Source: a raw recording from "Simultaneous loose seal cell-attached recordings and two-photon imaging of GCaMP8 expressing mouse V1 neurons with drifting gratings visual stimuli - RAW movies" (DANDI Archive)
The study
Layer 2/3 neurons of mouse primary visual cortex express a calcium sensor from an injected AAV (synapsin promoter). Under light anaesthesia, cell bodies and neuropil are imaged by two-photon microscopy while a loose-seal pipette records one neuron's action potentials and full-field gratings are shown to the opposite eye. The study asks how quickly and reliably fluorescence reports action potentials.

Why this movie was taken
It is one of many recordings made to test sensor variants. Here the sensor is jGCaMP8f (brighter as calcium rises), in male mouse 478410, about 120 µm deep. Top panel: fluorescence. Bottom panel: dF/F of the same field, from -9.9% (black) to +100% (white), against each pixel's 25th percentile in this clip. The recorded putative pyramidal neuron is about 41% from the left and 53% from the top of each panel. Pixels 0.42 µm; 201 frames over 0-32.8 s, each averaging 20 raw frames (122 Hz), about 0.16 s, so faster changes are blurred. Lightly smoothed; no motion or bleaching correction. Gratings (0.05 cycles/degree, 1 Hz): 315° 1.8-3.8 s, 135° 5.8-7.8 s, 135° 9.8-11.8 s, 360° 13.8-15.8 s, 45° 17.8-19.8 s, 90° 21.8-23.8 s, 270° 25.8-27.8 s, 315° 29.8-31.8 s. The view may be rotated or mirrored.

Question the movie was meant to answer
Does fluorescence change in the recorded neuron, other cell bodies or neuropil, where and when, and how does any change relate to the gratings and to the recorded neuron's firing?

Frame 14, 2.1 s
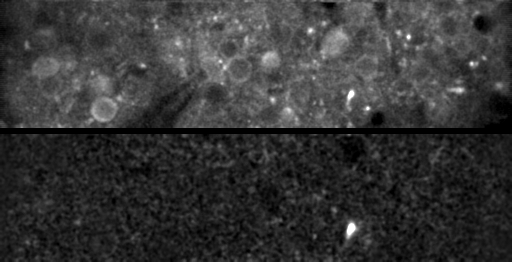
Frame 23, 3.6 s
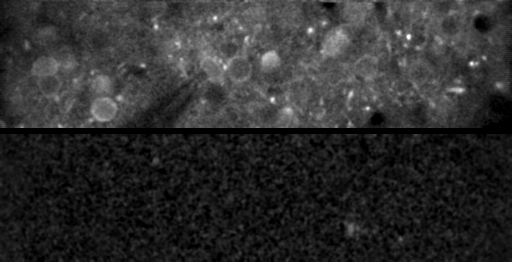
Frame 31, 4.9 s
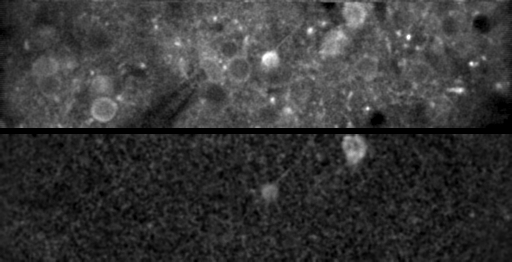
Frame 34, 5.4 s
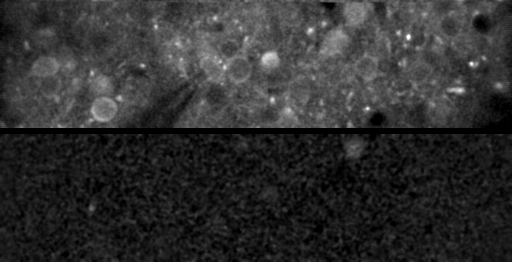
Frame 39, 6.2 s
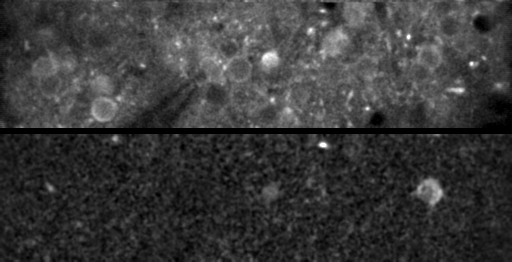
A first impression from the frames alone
A neuron whose visible events all fall between gratings: possible suppression by visual stimuli. Seen in the contact sheets and notes: this soma is raised at about 0.7-1.6, 9.0-9.8, 13.0-13.1, 17.5-17.7, 20.2, 28.0 (faint) and 32.6-32.8 s. All of these events start in a blank screen; only decaying traces (10.2, 13.9 s) overlap a grating. The notes called the cell spontaneous and did not test stimulus dependence in this direction. Gratings fill about half the clip, so seven independent event groups would all land in blanks by chance less than 1% of the time, before allowing for the choice of cell and non-independent bursts. Known: neurons suppressed by contrast or visual stimuli exist in mouse V1. Inference: gratings may inhibit this cell, or blanks may release it. A slow anaesthetised rhythm happening to miss the gratings is the main alternative. The 13.0 s and 28.0 s events are weak and could belong to an overlapping neighbour.

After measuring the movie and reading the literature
A neuron firing mostly between visual stimuli
One visual-cortex neuron brightened in 16 of 19 detected frames while the screen was blank, but at least one clear event began just after a grating appeared, and a single half-minute clip cannot tell suppression by the stimulus from chance.

The test that would settle this, the same neuron over repeated trials, cannot be run: there is one clip, with eight gratings once each.

A neuron at the far left of this field fires in short bursts, and the first reader saw every burst fall on the blank screen. The bursts are real: the soma brightens by up to 91% at 0.66 s and again near 9-10, 17.6, 20.2 and 32.6 s, with negligible drift. Sixteen of 19 event frames are in blanks.

'All' is wrong. At 13.93-14.10 s, just after the 360° grating appears, the soma brightens anew after a dark frame; this weak event survives every ROI and decay tried. Two other grating frames are less secure: 9.84 s could reflect a spike just before onset, blurred by averaging, and 17.88 s may be slow decay. Conversely, the 13.0 s event belongs to an overlapping neighbour, and two weak blank events had been missed.

How surprising is the bias? Circular shifts give p 0.015-0.025 by size and 0.04-0.09 by onsets; other shuffles give about 0.01-0.07. The cell was chosen for this pattern. It has the lowest circular p among 17 active ROIs here, 0.02, which selection alone gives about 29% of the time; none of 64 ROIs in five other movies reached 0.03. Twelve of its 16 blank frames come from three blanks, and two full blanks are empty.

The strongest evidence for suppression is that nothing is detected from 0.25 s after onset to the end of any grating, although injected events of 10% or more would have been found there as readily as in blanks. The late window was chosen afterwards (p 0.0007-0.0028, or 0.023 with large events only). A window-free version, the longest empty part of the stimulus cycle, gives p 0.004-0.013, or 0.06-0.22 after multiplying by 17 ROIs. A nearby bouton shows the same late gap (p 0.07). The baseline shows no dip beyond what neuropil subtraction could cause.

I therefore lean towards sparse spontaneous bursting that mostly missed the gratings (about 55%), with genuine suppression close behind (about 40%). Cause and cell type are untested. The recorded neuron fired no spikes and cannot help.

The source paper counts only increases, and the passages read do not mention this. Suppression by full-field high-contrast gratings is already known in mouse V1, in many VIP interneurons and rarely elsewhere (PMC7591255). What could be new is one unidentified cell under light anaesthesia, so interest is low.

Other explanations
1. True suppression by gratings, starting within about 0.3 s of onset (about 40%). FOR: 0 of 19 event frames late in gratings; arc p 0.004-0.013; detection there is as good as in blanks; such cells are known. AGAINST: arc p times 17 ROIs is 0.06-0.22; late window chosen after seeing data; frame 86 fires in a grating; two blanks also empty; no baseline dip beyond subtraction error; known cells come from awake mice.
2. Anaesthetised network rhythm in step with the stimulus by chance (about 3% as a distinct cause). AGAINST: 62 of 104 onsets in this field are in gratings. Not tested directly.
3. Artefact (under 2% for main events). AGAINST: shift at most 0.3 px, soma-shaped difference images, stable over neuropil coefficients 0, 0.7, 1. Neighbour bleed-through explains the 13.0 s event, and 20-frame averaging may move frame 61 across the grating onset.
4. Rebound at grating end. AGAINST: only 3 of 16 blank event frames lie in its first 0.5 s.

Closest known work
PMC7591255 (opened), VIP interneurons in mouse V1, eLife 2020: nearest. Same: mouse V1, full-field gratings, eight directions, 1 Hz, 2 s, grey blanks; high-contrast gratings of all directions significantly suppress a substantial fraction of VIP neurons, rarely other Cre lines. It cites de Vries et al. 2020 for VIP suppression by full-field gratings (PMC6948932, tried as a lead for that paper, was not in the open collection). Differs: mice studied with locomotion, GCaMP6f, identified types, 15-24 repeats and 30 blanks. Left as new: at most one unidentified cell under light anaesthesia.
PMC10060165 (opened): source; counts increases only.
PMC7092962 (not opened, abstract opening only): about half of mouse V1 cells respond to gratings, fewer superficially.
PMC3661981 (not opened, abstract only): most V1 neurons are suppressed by large stimuli, meaning surround suppression.

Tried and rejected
Drift, repeated frames, ROI choice and neuropil coefficient as causes of the main events: rejected. Poorer detection during gratings: rejected for events of 0.10 or more. Rebound: rejected. Field-wide blank preference: rejected, 62 of 104 onsets in gratings. My earlier view that all three grating events were secure: withdrawn; frame 110 fails with slow decay and frame 61 may straddle onset. Positive controls: 36 of 37 onsets in gratings in rec_15986860; in this field ROI x351, y93 (20 of 25 event frames late in gratings) has arc p 0.008. ROIs are automatic, some are boutons, and they are not all independent. A second ROI here, a bright bouton at x118, y97, also has 0 of 9 event frames late in gratings (arc p 0.072; circular p 0.14): weakly against pure chance, or a shared rhythm. Literature searches do not prove absence.

